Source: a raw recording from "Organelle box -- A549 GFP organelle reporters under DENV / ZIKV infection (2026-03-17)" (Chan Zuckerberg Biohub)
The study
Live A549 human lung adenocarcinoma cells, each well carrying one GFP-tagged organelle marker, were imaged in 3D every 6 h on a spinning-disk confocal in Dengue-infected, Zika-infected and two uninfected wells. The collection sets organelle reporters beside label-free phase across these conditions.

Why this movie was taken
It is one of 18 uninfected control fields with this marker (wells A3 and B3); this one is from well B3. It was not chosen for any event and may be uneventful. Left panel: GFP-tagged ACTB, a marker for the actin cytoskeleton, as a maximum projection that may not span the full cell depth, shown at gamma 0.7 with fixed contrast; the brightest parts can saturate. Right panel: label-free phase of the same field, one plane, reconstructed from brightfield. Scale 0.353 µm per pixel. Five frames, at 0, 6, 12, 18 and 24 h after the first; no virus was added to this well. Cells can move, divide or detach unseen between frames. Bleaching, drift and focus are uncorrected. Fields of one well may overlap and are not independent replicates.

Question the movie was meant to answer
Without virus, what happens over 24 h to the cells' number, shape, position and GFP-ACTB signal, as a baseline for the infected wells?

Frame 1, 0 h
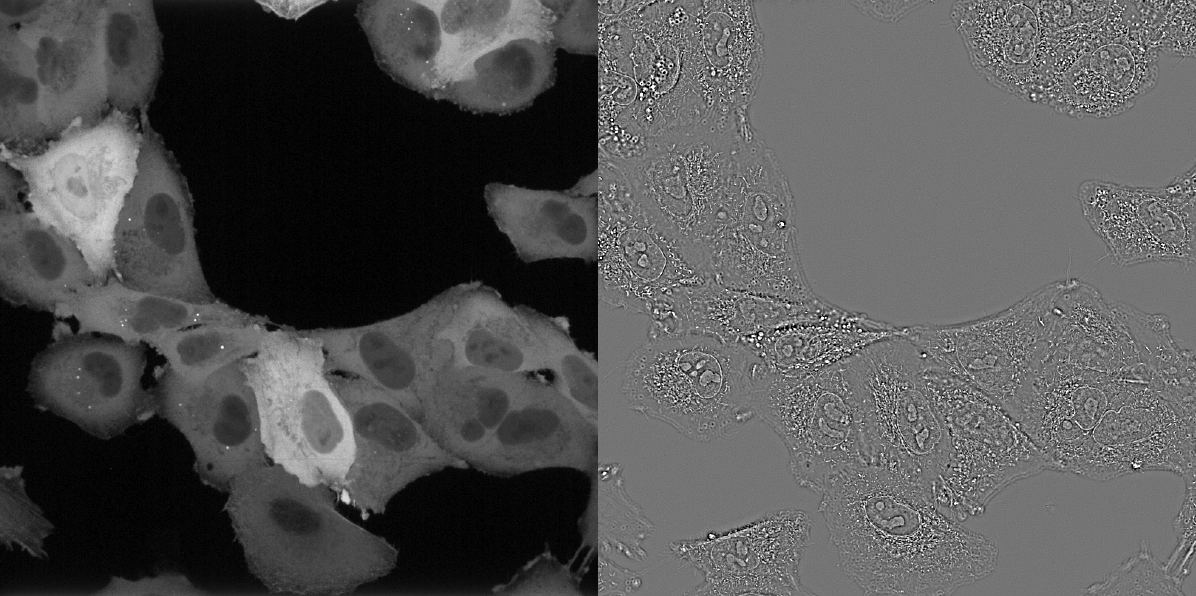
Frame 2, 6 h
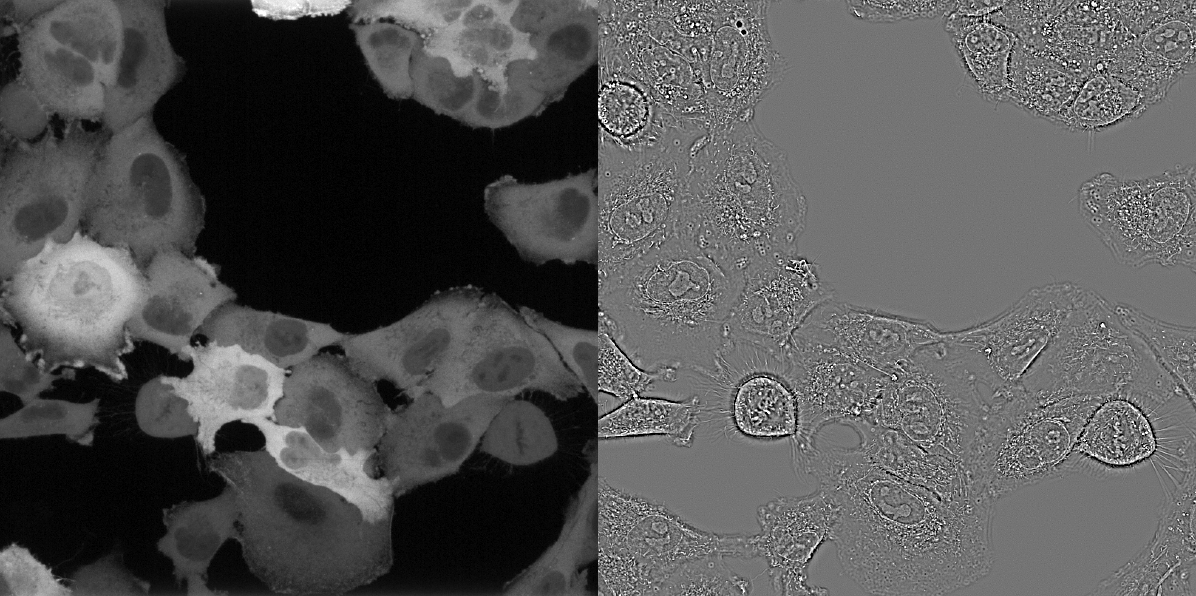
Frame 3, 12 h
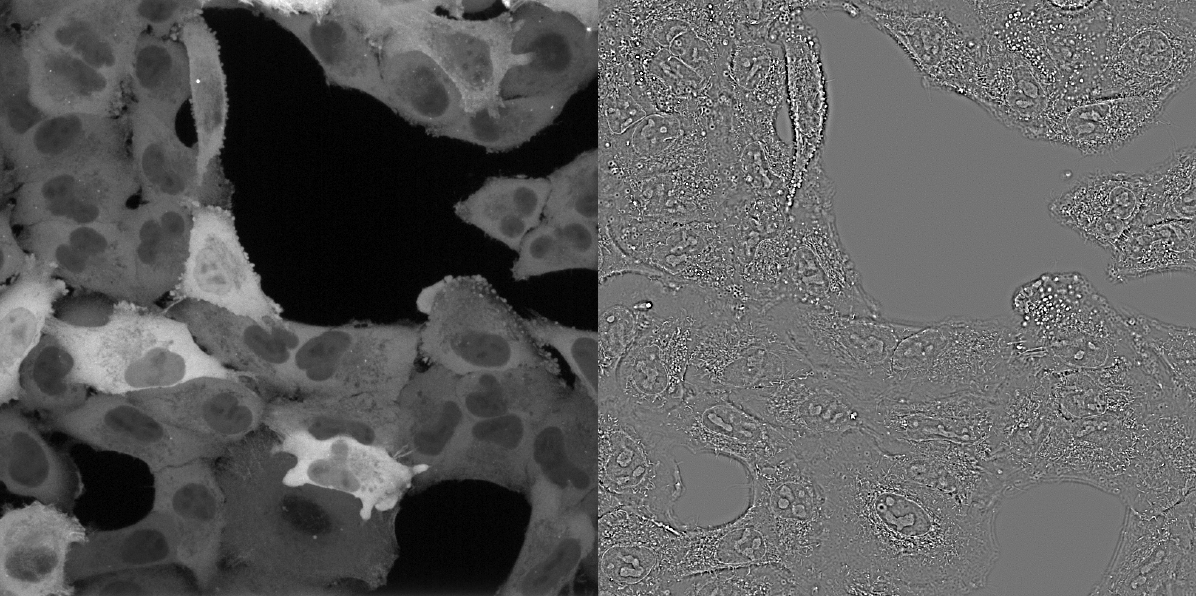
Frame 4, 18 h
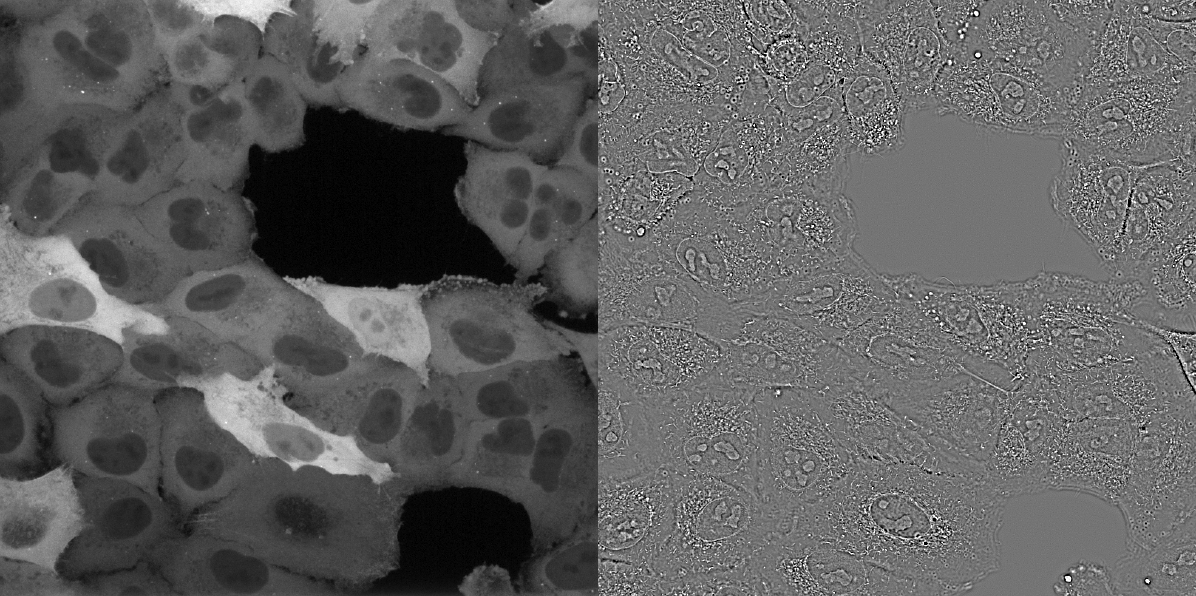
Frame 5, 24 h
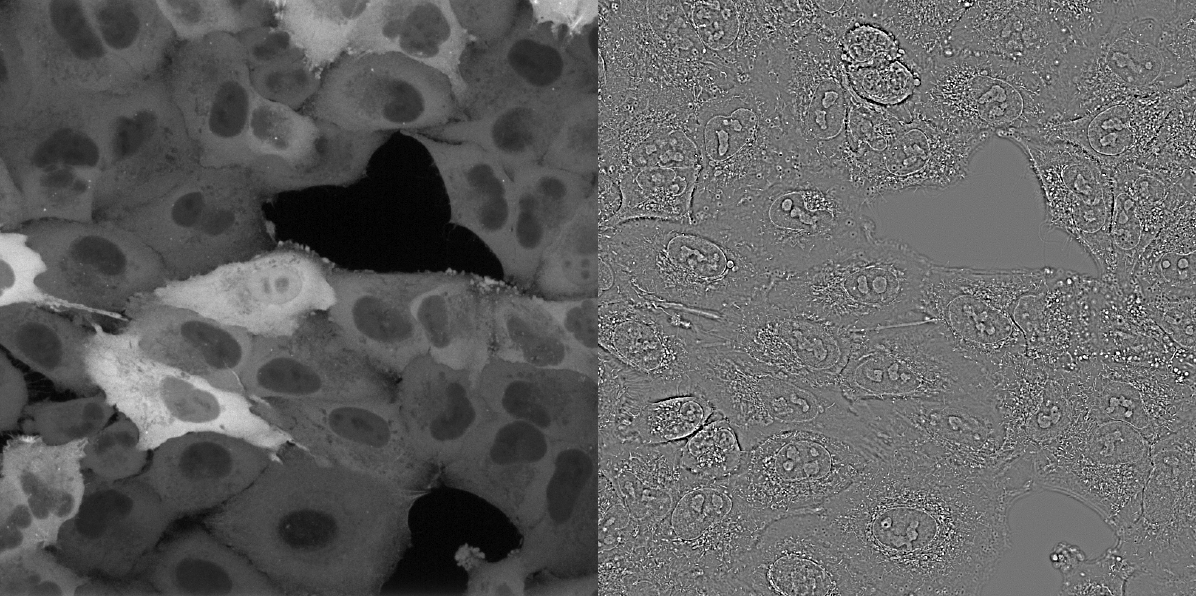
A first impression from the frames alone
Two kinds of bright cell: one with nuclear GFP about equal to cytoplasm, one with clear nuclear exclusion. Seen: some bright cells have nuclei nearly as bright as their cytoplasm, with dark nucleoli inside, while equally bright neighbours have clearly dimmer nuclei. High expression alone therefore does not explain the nuclear signal. The trait appears in one cell early and in two after 12 h, as expected if it passed to daughters, although that division was not seen. Inference: heritable differences in actin import/export, a nuclear actin state, or cleaved free GFP in one subclone. If it is free GFP, this matters for using brightness as an actin baseline in infected wells.

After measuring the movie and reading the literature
Some GFP-actin cells keep unusually bright nuclei
In uninfected lung cancer cells carrying a green actin marker, at least four cells in two fields of one well had nuclei about as green as the rest of the cell or greener, and the two that could be followed stayed so for 24 hours, while equally bright neighbours kept dimmer nuclei; the cause was not tested.

What cannot be tested comes first: there is no blot for free GFP, no FRAP, no single optical section and no independent actin stain. The cause is open; what follows separates what is seen from what is guessed.

Seen: in most cells the nucleus is darker than the cytoplasm; 612 automatically found nuclei have a median ratio of 0.53, from a detector that cannot find the exceptions. At least four exceptions coexist at 12 h, two in the main movie and two in another field of the same well. In the main movie, six measurements of nucleus-bright cells give 0.87-1.02 and seven of equally bright lower-cluster cells 0.54-0.65. Moving, scaling and rotating the ellipses leaves them apart, 0.85-1.12 against 0.52-0.74. In field 7, two of two followed cells keep the trait for 24 h (1.03-1.11 and 1.24-1.38), beside brighter cells at 0.34-0.46. Expression alone is therefore excluded. Phase matching gives no sign that these fields share cells (0.26 against 0.98 for a self match).

Could the projection have made it? It could bias the ratio, and tall A3 cells with blurred nuclei show how. But overlying cytoplasm should cover nucleoli as well. After the nucleolar floor is subtracted, the nuclear excess is still 0.24-0.36 against 0.11-0.21 in the main movie, and 0.34-0.53 against 0.05-0.16 in field 7. The main-movie margin is thin: with jitter the weakest nucleus-bright cell touches two nucleus-dim ones. Projection alone is unlikely, not excluded.

Against two clean kinds: ratios of 0.67-0.82 occur. Against simple persistence: a post-mitotic daughter reads 1.01 once, its sister 0.76, and the pair later reads 0.67-0.82. Against generality: 0 of 2 A3 fields and 0 of 2 infected fields show a clear case. Against inheritance: the division was unseen and one possible daughter was lost.

Guess: free or altered GFP, about 50%. Published EGFP alone is equal in both compartments (PMC2843706) and nearly absent from nucleoli (PMC2660426). Against this, the dim cell exceeds equality, and filament texture overlaps between groups, so it is no support. Altered transport of intact actin, as after RASSF1A loss (PMC6694222), is about 30%.

The record has no paper and no reporter details, and limited searches found no print report of this heterogeneity. The practical point is small: in this reporter, whole-cell brightness may not measure actin in every cell.

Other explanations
1. Cell-specific transport or monomer state of intact GFP-actin, about 30%. For: RASSF1A loss raises nuclear actin through impaired exportin-6 export (PMC6694222); a ratio above 1 could fit. Against: nothing in the pixels specifically supports it. Not excluded.
2. Projection, cell height or focus as the main cause, about 12%. For: maximum projection only; blurred filled-looking nuclei in tall A3 cells; the floor-corrected margin is thin. Against: sharp nucleoli limit overlay; the floor-corrected excess is still larger; the trait persists as shape changes.
3. Transient post-mitotic or cell-cycle state, about 8%. For: one daughter in field 7 reads 1.01 at 6 h, its sister 0.76; the 12 h main-movie cells may be recent daughters. Against: 2 of 2 followed cells persist 24 h without dividing; the post-mitotic pair later reads 0.67-0.82.
4. High expression, gamma or saturation alone: rejected by brightness-matched neighbours, the dim nucleus-bright cell, and checks.

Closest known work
Nearest: PMC2843706 (opened, passages): EGFP alone is equal in nucleoplasm and cytoplasm of COS-7 cells. Same pattern; differs in that free EGFP was intended.
PMC2660426 (opened, passages): eGFP oligomers fill nuclei, are nearly excluded from nucleoli, and decline with size. No actin.
PMC6694222 (opened, passages): RASSF1A silencing raises nuclear actin in HeLa. A rival mechanism; no persistence in single cells in passages read.
PMC9437273 (opened, passages): cites GFP-actin's uneven distribution and fast import.
PMC4628621 (opened, passages): beta- and gamma-actin nuclear ratios in A375.
PMC5030641 (opened, passages): EGFP-actin and NLS-actin HaCaT lines; nuclear level forced.
PMC12860355 (opened, passages): importin-9 biochemistry.
PMC5638588: not in the open collection.
What is left as new: only that a minority of cells in this reporter culture differ persistently, at least 4 cells in one well.

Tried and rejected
- Dark-nucleus segmentation: blind to nucleus-bright cells, used as background only.
- Filament texture as a test of polymer: inconclusive, no longer counted as support.
- GFP tile matching for field overlap: uninformative, 0.92 in both pairs; phase matching used instead.
- GFP drift registration: weak because cells move.
- Late DENV_3 values (0.54, 0.69): poor ellipse on a lobed nucleus and unproven link; not used.
- Expression, saturation, gamma, black point: rejected as sole causes.
- Inheritance: not established.

